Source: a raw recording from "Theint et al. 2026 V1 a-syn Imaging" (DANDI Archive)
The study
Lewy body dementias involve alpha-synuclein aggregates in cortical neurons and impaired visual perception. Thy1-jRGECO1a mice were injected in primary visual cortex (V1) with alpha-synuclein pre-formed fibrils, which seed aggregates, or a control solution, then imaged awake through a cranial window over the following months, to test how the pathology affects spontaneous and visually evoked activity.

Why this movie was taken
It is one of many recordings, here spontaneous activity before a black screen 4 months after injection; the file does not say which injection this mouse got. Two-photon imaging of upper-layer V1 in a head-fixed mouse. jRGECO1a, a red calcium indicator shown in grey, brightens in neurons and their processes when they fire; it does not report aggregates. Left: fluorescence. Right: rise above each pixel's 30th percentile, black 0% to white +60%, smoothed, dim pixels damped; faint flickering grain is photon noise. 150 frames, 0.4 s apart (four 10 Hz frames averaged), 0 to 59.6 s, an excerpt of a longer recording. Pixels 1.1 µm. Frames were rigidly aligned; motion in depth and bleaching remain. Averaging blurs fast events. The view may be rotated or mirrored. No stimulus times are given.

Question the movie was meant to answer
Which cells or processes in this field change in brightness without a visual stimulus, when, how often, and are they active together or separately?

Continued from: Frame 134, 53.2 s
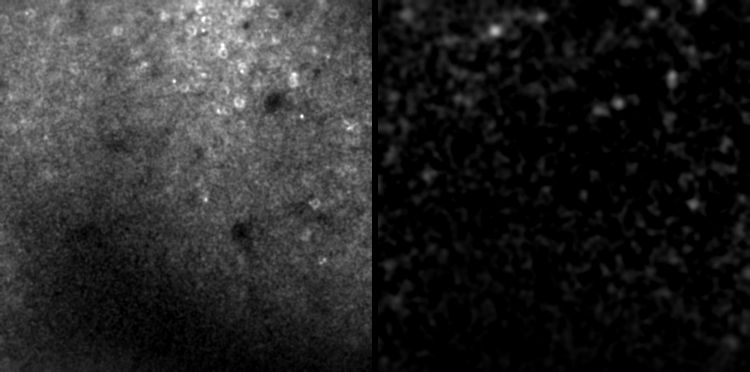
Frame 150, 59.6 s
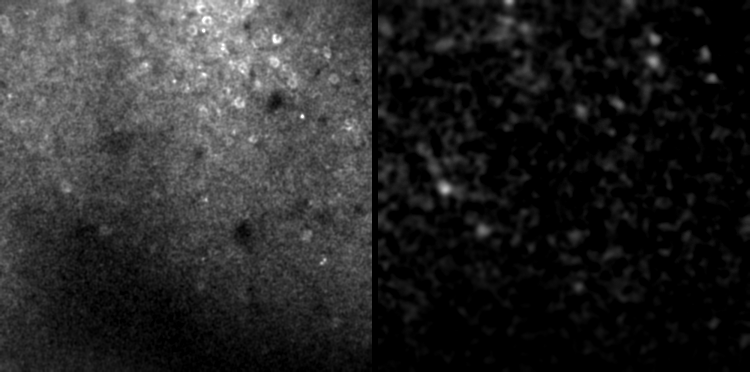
The network produces one of its clearest co-active events, falls silent, then returns to staggered firing. Several somata start at 54.0 s, and by 54.4 s at least nine are raised together: the farther of the two above the dark gap is strongest and its body looks filled, with others at the cluster's lower margin, below it and on both flanks. At 54.8 s some have dropped out, others persist and a new soma joins, and by 55.2 s only the one above the gap remains clearly raised, probably after more spikes. A shared recurrent or arousal-related volley could recruit these cells, each adding its own number of spikes.

At 56.0 to 56.4 s the signal falls across the whole field, yet the constant compact dots do not dim and rings stay sharp, so this lull is probably a real drop in neuropil calcium. The soma just below the gap then fires at 57.6 s, and far-flank and lower cells at 58.4 s. A soma beyond the gap bursts at 58.8 s, the far one above the gap joins it at 59.2 s, and by 59.6 s a far-flank neuron with a short streak, probably a dendrite, is brightest. A weaker soma at the dim region's margin shows that some cells there can be detected.

Over the minute, neurons mostly burst separately, with brief partial coactivation; movement and unknown injection status prevent any conclusion about pathology.

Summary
Excitatory neurons in upper V1 receive recurrent, thalamic and arousal-related input. Spikes admit calcium, jRGECO1a brightens, and clearance dims it, here usually within one or two 0.4 s frames; in Thy1-jRGECO1a V1 the signal halves in 0.11–0.18 s [PMC6181368]. Without a visual stimulus, firing was sparse and staggered. Small groups fired at 0.4–0.8 s and 7.6–9.6 s. A lull from 10.8 s was broken by single cells, such as those at 11.6 and 13.6 s. Mixed activity at 15.6 s gave way to an edge cell bursting at 16.4 s. Many rings came into focus from 18.4 to 22.4 s. A cluster neuron burst amid quiet neuropil at 22.8 s. After near silence at 25.2 s, the neuron beside the dark gap climbed to a peak at 26.8 s. Several cells rose at 29.6 s, and the corner neuron was strongest at 30.4 s as the haze fell. Neuropil then switched on and off every second or two, with a strong single-cell burst at 38.0 s. About a dozen somata rose at 42.4 s, more at 45.2 s during another depth shift, and at least nine at 54.4 s; the field was quiet at 56.4 s and scattered cells were active again by 59.6 s.

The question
The movie answers in good part. About 125 soma-sized spots brightened, giving roughly 250 rises in the minute; about three quarters lasted one frame and 96% at most two, and half the spots rose only once. A few thin streaks, probably dendrites, also brightened. Most rises were separate (11.6, 13.6, 22.8, 30.4, 38.0 s), yet cells coincided more than shuffled timing predicts, even leaving out the two clear depth shifts, with up to nine of these spots together and never the whole population. More cells were active when the neuropil haze was high (correlation 0.35). Some recur: the neuron beside the dark gap around 3.6, 5.2, 9.2, 26.8, 42.4, 48.0, 49.6 and 52.0 s, one corner neuron at 20.0, 29.6 and 30.4 s, another at 13.6 and 38.0 s. Spike counts and firing order remain unclear, because 0.4 s averaging merges events and depth shifts make rings appear. Nothing can be concluded about pathology.

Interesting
1. Strong bursts occur while neuropil stays near baseline (22.8, 30.4, 36.8 s). Output of these cells may be driven by a few strong inputs or intrinsic excitability rather than widespread local drive. Moderately sure of the bursts, unsure of the cause. Test: faster imaging with a calcium-insensitive second fluorophore, plus targeted patch recording.

2. The field-wide haze is probably real neuropil calcium. It swings by about 10% within 0.4 s, dim region included, while constant compact dots do not follow, which argues against illumination; neuropil in V1 is known to be coherent over at least 200 µm [PMC5519560]. Moderately confident; depth motion may add. Test: record pupil, running and local field potential together with imaging.

3. Compact dots stay bright while neighbouring somata flicker, favouring indicator trapped in lysosomes, reported in these mice [PMC6181368], which could raise baseline and shrink apparent transients. Moderately sure they are not active processes, less sure of their identity. Test: lysosomal co-staining, comparing dot density with age and injection, since alpha-synuclein pathology may alter lysosomes.

